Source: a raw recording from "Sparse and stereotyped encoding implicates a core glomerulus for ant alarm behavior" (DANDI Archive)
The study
The authors image odour-evoked calcium signals in the antennal lobe, the first smell centre of the brain, in living clonal raider ants (Ooceraea biroi). They ask how alarm pheromones are represented across its glomeruli and how alike this is between individuals.

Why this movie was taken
It is one of many recordings with alarm pheromones, general odorants or paraffin oil (negative control), collected to compare odours and ants. Here a worker, 92-99 days into adulthood, received the alarm pheromone 4-methyl-3-heptanone (48%) from 2.3 to 7.3 s. Olfactory sensory neurons express GCaMP6s (ObirOrco-QF2, 15xQUAS-GCaMP6s), brighter when calcium rises; their axons end in the glomeruli. Right antennal lobe, lateral up and anterior right, though the picture may be rotated or mirrored. Left panel: fluorescence, dim planes brightened. Right panel: rise over the first two volumes, black 0% or less to white +180%; falls are not shown, and movement or depth drift can cause speckle, patches or bright edges. Two-photon maximum projection of 8 of 33 planes (35-140 µm deep), so depths are merged; sideways movement corrected per plane, bleaching not corrected. 40 volumes, about 1.2 s apart, 0 to 47.18 s; 0.385 µm per pixel.

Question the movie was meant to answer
Does fluorescence change in the antennal lobe around the odour, and if so where, when and for how long?

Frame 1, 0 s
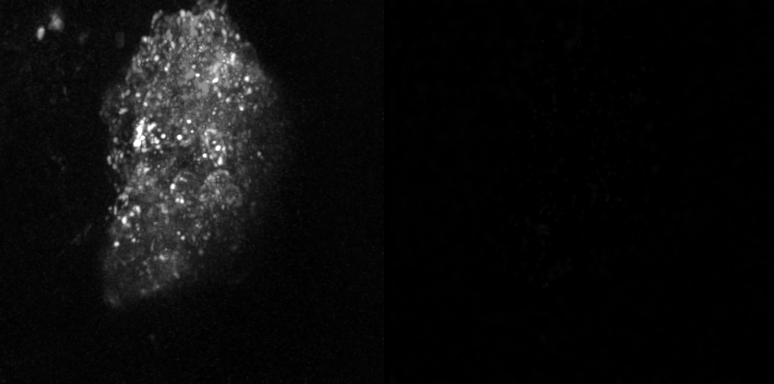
The antennal lobe is the ant's first smell centre, where olfactory sensory neuron axons from the antenna sort into glomeruli, generally one per receptor type. In this species there are about 500, as known from other work. An odorant opens receptor-Orco channels in the antenna, the neurons fire, and calcium enters their axon terminals, triggering transmitter release onto projection neurons and local interneurons. GCaMP6s sits only in the sensory neurons, so the movie reads the input to the lobe, not its output. The experiment asks which glomeruli take up the alarm pheromone 4-methyl-3-heptanone, whether few or many, and how long their calcium stays raised.

The odour is still 2.3 s away, and the sensory axons are at rest. Their baseline GCaMP6s outlines the lobe, with a diffuse neuropil glow, some rounded units that are probably glomeruli, and many bright puncta, perhaps axon swellings, fine bundles or reporter accumulations. Brightness here partly reflects expression and axon density, so the bright spots need not be active. The rise map is almost empty, as it must be, since this volume helps define the baseline; it does not exclude steady spontaneous firing.

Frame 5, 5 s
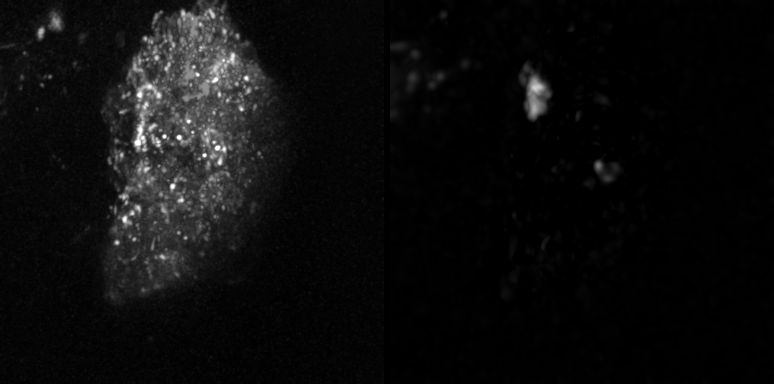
The sensory axons are now responding to the alarm pheromone, and the response is sparse. About 2.5 s into the odour, GCaMP6s has risen strongly in one elongated patch, about 17 µm long, near the edge of the lobe, probably its posterior side, and more weakly in a smaller spot nearer the lobe's centre. Calcium has probably entered the terminals of neurons whose receptors bind 4-methyl-3-heptanone, while most of the lobe shows no clear rise. The larger patch is lobed, so it may be several neighbouring glomeruli, or units at different depths merged by the projection.

The large patch was only faintly raised a volume earlier, 1.3 s after odour onset, then climbed steeply. Odour delivery, neuronal firing and the slow sensor probably all add to that lag. The speckle scattered through the lobe in that earlier volume has mostly gone, which fits small movement better than firing. Puncta outside the lobe also brightened; they could be labelled processes or tissue shifting into focus, so I would not count them as glomeruli.

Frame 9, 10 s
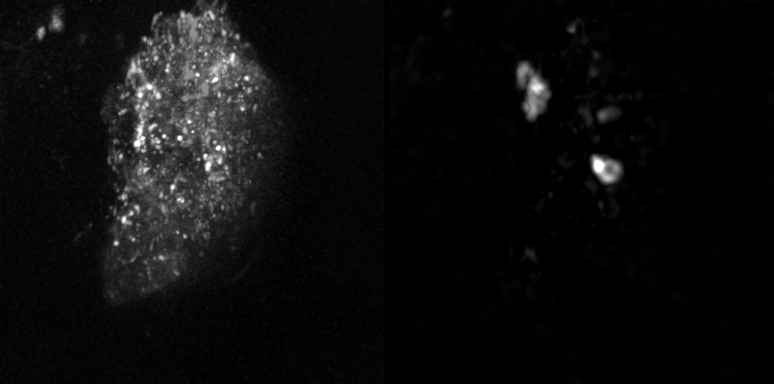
The response strengthens, and the active units follow different time courses. The elongated patch was already near its plateau at 5 s, while its neighbouring lobe was still filling in, which supports several glomeruli rather than one. The smaller unit, more central in the lobe, climbed steeply by 6 s and soon outshone the first, so its input started later or rose more slowly. It now forms a ring with one very bright side: perhaps one glomerulus with sensory terminals around its rim, as in other Hymenoptera, or two units overlapping in depth.

The odour ended at 7.3 s, yet neither unit has clearly dimmed. Slow GCaMP6s decay, lingering odour and continued firing could all sustain the signal. A third, weaker patch, lateral to the ring, has kept rising since odour offset, which favours persisting drive there, although depth drift is possible. The puncta outside the lobe have faded, and the rest of the lobe shows only faint, inconsistent rises, so detectable input remains sparse.

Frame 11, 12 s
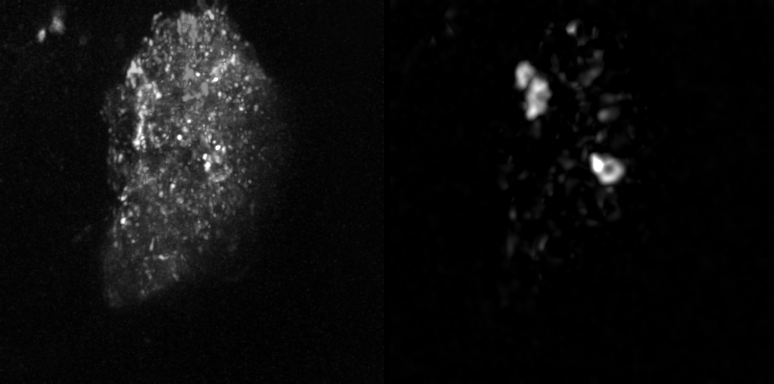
The sensory input to the two main sites is holding, almost 5 s after the odour ended. The ring is about as bright as before, though its brightest side is at the top of the display range, so a small fall there could be hidden. The elongated patch is also still strong. In other neurons GCaMP6s usually fades over a second or two, so sensor decay alone probably cannot explain this. Odour lingering at the antenna, continued firing or slow calcium clearance in the terminals could, and the movie cannot separate them.

The ant's brain probably moved in depth in the latest volume: the labelled puncta changed pattern and faint speckle appeared across the lobe together, so I would not read this as newly recruited glomeruli. The redistribution within the elongated patch may have the same cause. The weaker lateral patch changed outline but held its level, about a fifth above baseline, so the calcium its terminals gained after odour offset has not been lost.

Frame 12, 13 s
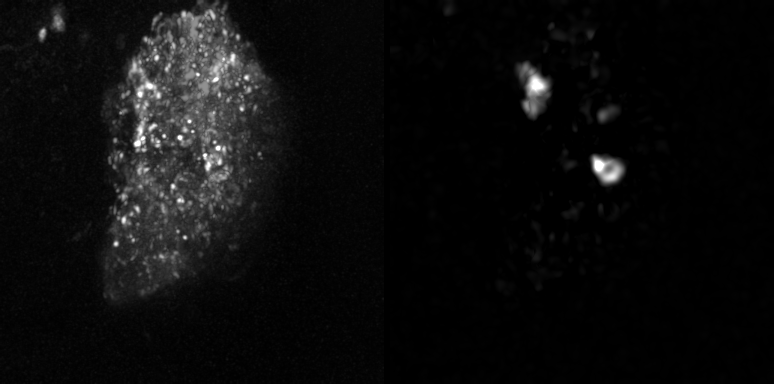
The sensory terminals of the ring are still loaded with calcium nearly 6 s after the odour ended, and its shape and brightness are almost unchanged. The faint speckle across the rest of the lobe has mostly vanished within one volume, and the labelled puncta have changed pattern again. This supports a brief movement of the brain at 12 s rather than a wave of weak glomerular recruitment. Because the ring came through that movement intact, its signal is more likely to be genuine sustained input.

The weaker lateral patch also stayed while the speckle around it cleared, so it is probably a real, weakly driven unit, although no longer clearly rising.

The elongated patch is harder to read: its middle has brightened while its two ends have dimmed. Calcium in separate glomeruli could be diverging, but so abrupt a change alongside a shift in the puncta more probably reflects different depths being sampled.

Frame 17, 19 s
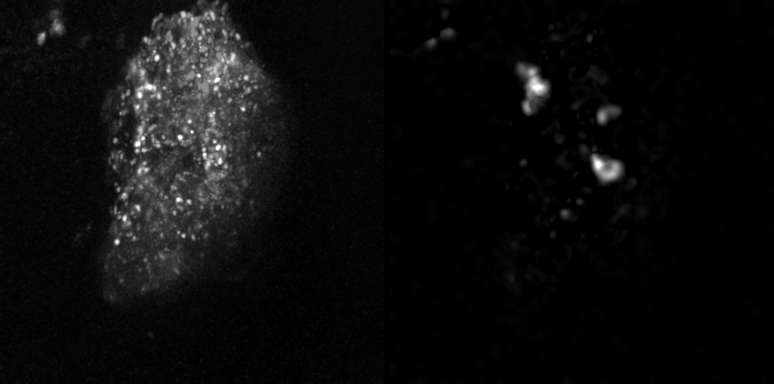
The ring's sensory terminals are probably starting to clear their calcium, almost 12 s after the odour ended, but not smoothly. Averaged over the ring, the rise dropped from about 70% to about 50% between 15 and 17 s, mainly in its rim, and has since held; the bright corner is still at the top of the display range. A step of that kind could come partly from a depth shift. So slow a decline still favours lingering odour, continued firing or slow calcium clearance over sensor decay alone.

The weaker lateral unit went the other way, brightening by 16 s into a curved band and further by 19 s. Uniform bleaching cannot explain a rise. Either its neurons are driven late, or drift has exposed more of one glomerulus's rim.

The elongated patch dimmed at 18 s and its middle recovered at 19 s, when small spots and the puncta outside the lobe also brightened. That pattern fits movement better than a second burst of firing, so I would add no new glomeruli.

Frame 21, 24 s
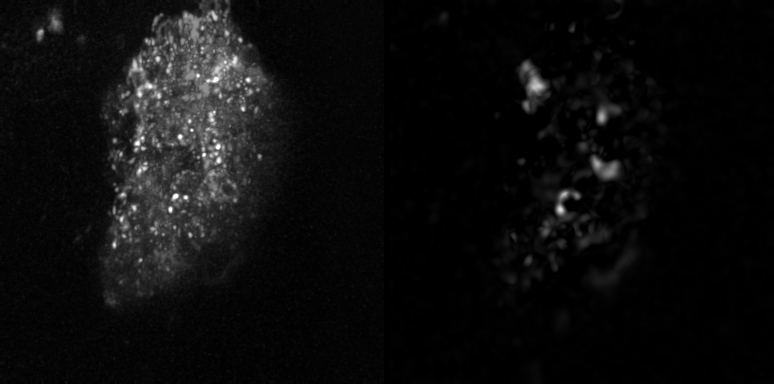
The sensory terminals of the ring are still losing calcium, about 17 s after the odour ended. Its bright corner has faded and the rim has opened into a crescent, although it remains well above baseline. The elongated patch stayed bright until 22 s, then dimmed over two volumes. Its medial end has been fading for longer and is now below half its early level, so inputs within the patch may be ending at different times. The weaker lateral unit peaked at about 22 s, with its brightness concentrated at one end. The gradual losses fit calcium clearance or fading drive, with bleaching and depth drift as possible contributors.

A new curved signal medial to the ring is probably not late recruitment. It sits on three bright labelled puncta arranged in an arc, where weaker spots had already glowed, so it looks like labelled swellings moving into better focus rather than a glomerulus filling with calcium. Speckle in the same region and a streak at the lobe's edge came at 21 to 22 s, weakened at 23 s and returned with it, which points to repeated brain movement. Spontaneous firing in these few swellings remains possible.

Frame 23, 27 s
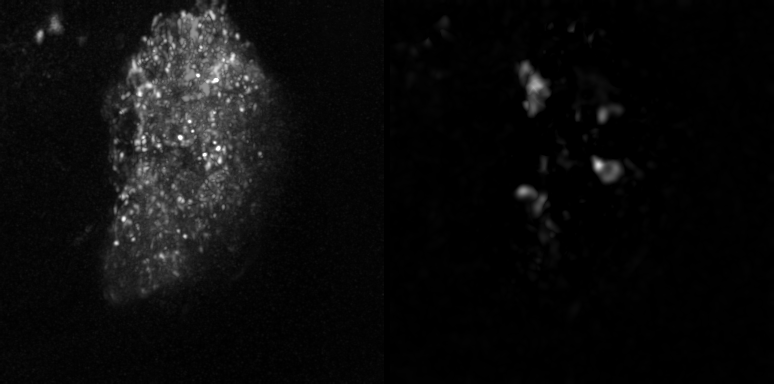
The sensory terminals at the three established sites still hold raised calcium, almost 20 s after the odour ended, but they are clearly losing it. The ring closed again at 27 s and one corner of its rim brightened, so a change in the depth sampled contributed to its opening into a crescent. The brain now resembles its early position again, which allows a fairer comparison: the ring's average rise is about half that at 8 s, and the elongated patch has lost roughly a third to a half, although it flared briefly at 25 s. The whole lobe's glow has fallen by less than a tenth since the start, so bleaching is too small to explain this. The lateral unit has dropped to nearly half its 22 s peak.

The curved signal medial to the ring broke into spots at 25 s and was gone by 27 s, which supports movement over late recruitment. A two-lobed patch then appeared posterior to it within one volume, as the puncta changed pattern and the surrounding speckle cleared. Its smooth, compact shape could be a glomerulus, spontaneously active or newly brought into view, but its abrupt arrival makes movement the likelier cause for now.

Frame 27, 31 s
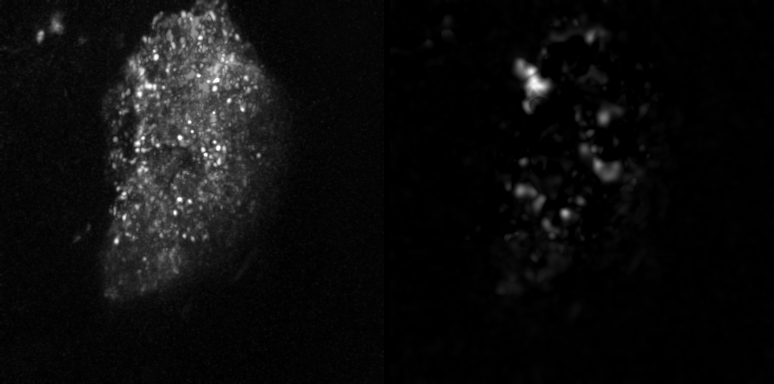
The ring's sensory terminals are probably still losing calcium, about 24 s after the odour ended, but the brain is moving in depth as well. The ring opens at 28 s, closes at 29 s and reopens at 30 s, while the elongated patch switches between two outlines in step. Such alternation fits tissue shifting between depths, perhaps through muscle or pumping movements, better than repeated bursts of firing. Still, the ring's bright corner is clearly weaker in the open views at 30 and 31 s than at 28 s, so some of the decline is likely to be real.

The elongated patch brightened strongly at 31 s, just as speckle and curved edges spread across the lobe, so I would not call it renewed firing. The lateral unit held.

The two-lobed patch survived every switch, so I leaned too hard on brief movement at 27 s: a glomerulus with late or spontaneous input is now more plausible, although a lasting depth shift could also expose it. A small spot medial to the ring came, vanished and returned; it coincides with one of the labelled puncta of the earlier arc, so it probably marks focus rather than a glomerulus.

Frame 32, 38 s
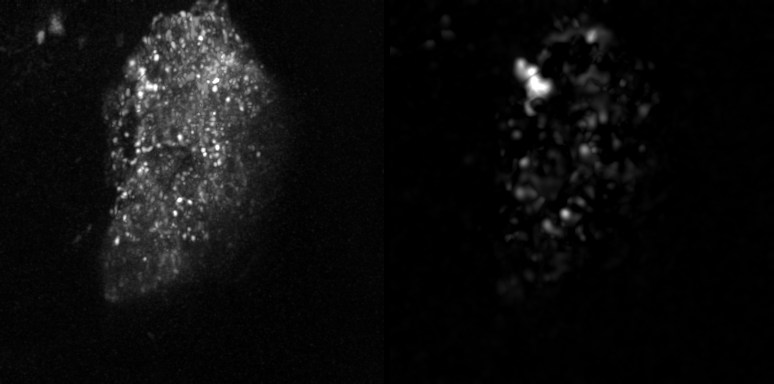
The ring's sensory terminals have lost most of their detectable signal about 30 s after the odour ended, probably through calcium clearance and depth drift together. The ring's remaining crescent held until 33 s, dropped at 34 s, partly returned at 35 s and was barely distinguishable by 38 s. The lateral unit broke into faint fragments over the same period. Because the brain still alternates between two depths, like views are the fair comparison: the crescent weakened from 33 to 35 s, and again from 31 through 34 to 36 s. That strengthens the case for a real decline.

The elongated patch's lateral two-thirds went the other way, flickering with the movement but brightening within both views, while its medial end stayed low. Uniform bleaching cannot explain the rise. Late drive to some of these neurons is possible, but the gain came as speckle spread through the lobe, so lasting drift is at least as likely.

The two-lobed patch has dimmed by about a third at its brightest point and is harder to pick out among the speckle. The spot medial to the ring has persisted on its labelled punctum. The spreading speckle points to movement rather than recruitment.

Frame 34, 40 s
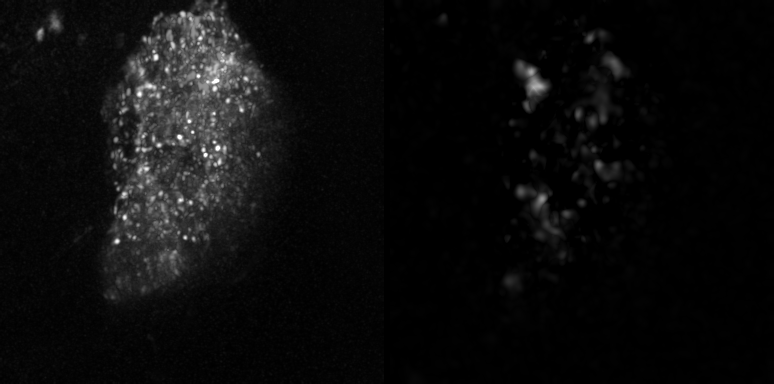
The elongated patch is the only site still carrying a strong signal almost 33 s after the odour ended, and its sensory terminals have dimmed sharply over two volumes, losing about a quarter at 39 s and more by 40 s. Calcium may be clearing there, but nearby puncta also changed at 40 s, so a switch in sampled depth could explain much of the loss. This reversal weakens the case for late drive to these neurons. A dark seam still divides the patch, consistent with neighbouring glomeruli.

The scattered speckle also thinned at 40 s, and with the shift the older sites became easier to recognise. A weak crescent stands at the original ring's place, so its terminals may keep a little raised calcium that the other depth hides. The two-lobed patch, posterior and medial to it, is distinct again. A smooth patch on the anterior-lateral side is new. It lies about 20 µm from the lateral unit, so it is probably a different structure, brought into view or weakly driven. The brightest medial spot faded, as a labelled punctum leaving focus would.

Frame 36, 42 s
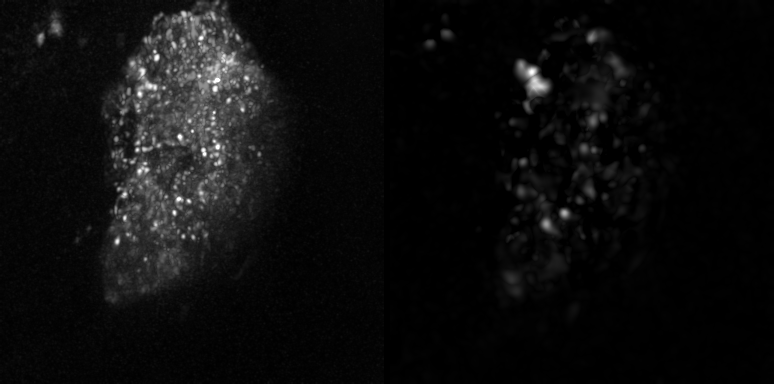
The elongated patch's sensory terminals still hold strongly raised calcium about 35 s after the odour ended. The patch regained brightness in stages at 41 and 42 s, with its dark seam in place, so the dimming I noted at 40 s was probably mostly a change in sampled depth rather than calcium clearing. Only its lateral two-thirds regained much; the medial end, strong during the odour, stayed low. Renewed firing is possible, but speckle spread again through the lobe and the puncta outside it brightened by 42 s, which makes movement the simpler explanation.

The crescent at the original ring's place and the two-lobed patch, both recognisable at 40 s, sank back into the speckle by 42 s, and two compact medial spots stand out instead. These spots persist, but they resemble labelled puncta more than whole glomeruli. The anterior-lateral patch remains at about the same level. No clear ring has reappeared, so most of its loss still looks lasting, through calcium clearance, drift or both.

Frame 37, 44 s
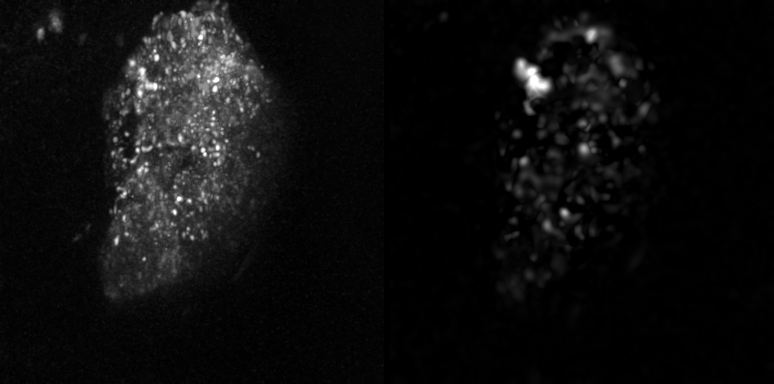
The sensory terminals of the elongated patch carry even more signal about 36 s after the odour ended. Both halves brightened, and the raw fluorescence at the same place on the posterior edge also rose. The patch kept its recent outline, with the dark seam narrower but still visible, so the same neighbouring glomeruli are probably involved. Bleaching cannot explain this gain. Late drive or spontaneous firing could, but so could these glomeruli moving further into the sampled depths.

Movement is clearly present: the curved edge along the lateral margin, seen on and off since 31 s, brightened again, speckle spread through the lobe, and the labelled puncta changed pattern. The puncta outside the lobe faded while the patch brightened, so their rise at 42 s was weaker support for a shared movement than I suggested.

The anterior-lateral patch gained about half again in the same volume, which fits the same shift, though a weak late input is not excluded. The two medial spots dimmed slightly as a compact central one brightened, which looks more like shifting puncta than a newly driven glomerulus. The ring has not returned.

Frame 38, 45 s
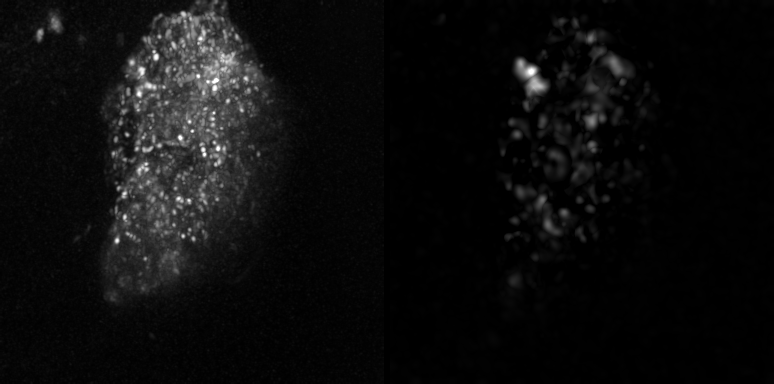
The elongated patch's sensory terminals still hold the strongest signal about 38 s after the odour ended, but the patch lost its 44 s gain within one volume. The half nearer the lobe's centre dimmed most, to about half, and the dark seam widened, which supports separate neighbouring glomeruli. Calcium could be falling faster in one of them, but a change in sampled depth explains the abrupt reversal better and weakens the case for late drive.

The anterior-lateral patch held its level and spread into a thick band beside a dark round core, much as a glomerulus with terminals around its rim would look. It lies about 20 µm from the earlier lateral unit, so it is probably a different glomerulus.

A faint, open ring also appeared in the central lobe. It is about 20 µm posterior to the original ring, whose own place shows almost nothing, so it is another structure, probably a glomerulus exposed by the depth shift. The lateral curved edge nearly vanished and the central spot faded at the same time, so movement probably links these changes.

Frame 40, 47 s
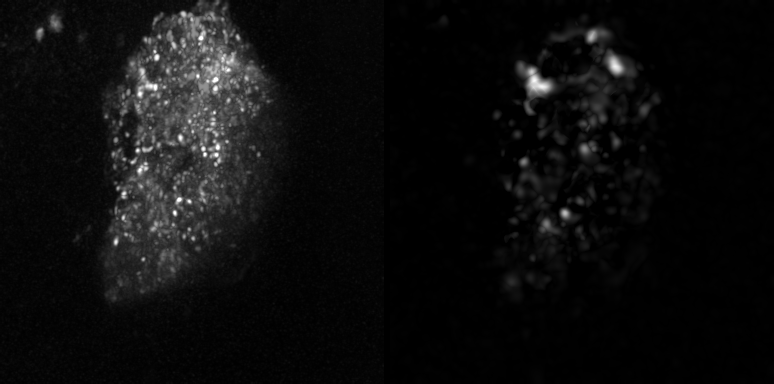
The elongated patch's sensory terminals still hold a strong signal at the end of the recording, about 40 s after odour offset, but its two halves have swapped. By 46 s the half nearer the lobe's centre regained brightness while the outer half dimmed, and this held at 47 s. That reverses the 45 s change, so a shift in sampled depth across neighbouring glomeruli is likelier than calcium clearing faster in one.

The anterior-lateral band condensed over two volumes into a compact patch and doubled in brightness, the end of an uneven climb since 39 s. Late or spontaneous drive is possible, since it rose through several switches of depth, but the curved lateral edge returned with a bright spot at 46 s, so slow drift could also expose it. The faint central ring had nearly gone by 47 s, so it shows no new input.

Overall, the early input at the elongated patch and original ring is the clearest odour response: sparse, starting during the pheromone and outlasting it. The ring later faded, and so did the patch's medial end, to about a quarter of its early level. How long calcium stayed raised in the rest of the patch remains uncertain because of drift.

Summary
In the antennal lobe, olfactory sensory neuron axons carry odour signals into glomeruli, generally one per receptor type, where calcium entry triggers transmitter release. GCaMP6s reports this input, not the lobe's output.

The axons were at rest at 0 s. During the alarm pheromone (2.3-7.3 s), calcium rose at an elongated, probably multi-glomerular site near the posterior-lateral edge, faintly at 3.6 s and strongly by 5 s. A more central ring-shaped unit climbed by 6 s and became brighter, and a weaker lateral patch grew around 10 s and peaked near 22 s. Most of the lobe showed no clear rise.

The input outlasted the odour: both main sites were strong at 13 s and still raised at 27 s, when the ring stood at about half its 8 s level. The ring fell in steps from about 16 s and was barely distinguishable by 38 s. The elongated site's medial end also faded, to about a quarter, while the rest stayed bright to 47 s with fluctuations. A two-lobed patch appeared at 27 s and was still recognisable at 40 s. From about 21 s, repeated depth movement mixed speckle and edges with any real signals.

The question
Yes, but the movie answers only partly. Where and when the response began is clear: the elongated site and ring are absent at 0 s, rise during the odour, and stand out compactly at 13 s, when speckle is low. A second trial of the same odour in this ant shows both sites in the same order, and the lateral patch too. Paraffin oil alone gave only movement-like speckle and an isolated late spot, without either main site. So the response follows the odour, not the air puff. Sparse input fits other work, where only a few of about 500 glomeruli respond (PMC11265976).

Duration is less clear. Views at similar depth show real decline by 27 s, more than the small bleaching explains. The elongated patch's late brightness grew with the speckle, in the second trial as well, so it is probably partly drift. The late anterior-lateral patch cannot be separated from movement. Other odours would be needed to show pheromone specificity.

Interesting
1. Sensory terminals stayed loaded with calcium long after the odour. Lingering pheromone, continued firing or slow clearance could cause this, perhaps prolonging alarm. I am confident of persistence to 13 s and, from like views, to about 27 s; less so later. Measuring odour decay with a photoionisation detector while recording antennal spikes, at lower doses too, would separate these causes.

2. The ring reached half its rise about 1.4 s after the elongated site but grew brighter. Their receptors could differ in sensitivity or kinetics, or the inputs could undergo different presynaptic inhibition. The order repeats, but planes within each 1.2 s volume are scanned in turn, so part of the delay may be sampling. Faster single-plane imaging across concentrations, with GABA receptor blockers, would test it.

3. The ring's signal lay around a dark core, suggesting sensory terminals concentrated at a glomerulus's rim, as in most honeybee glomeruli (PMC3807565). I am moderately sure, since overlapping depths could mimic it. Unprojected planes, followed by synaptic and projection neuron labelling of the same lobe, would show whether it is one glomerulus.

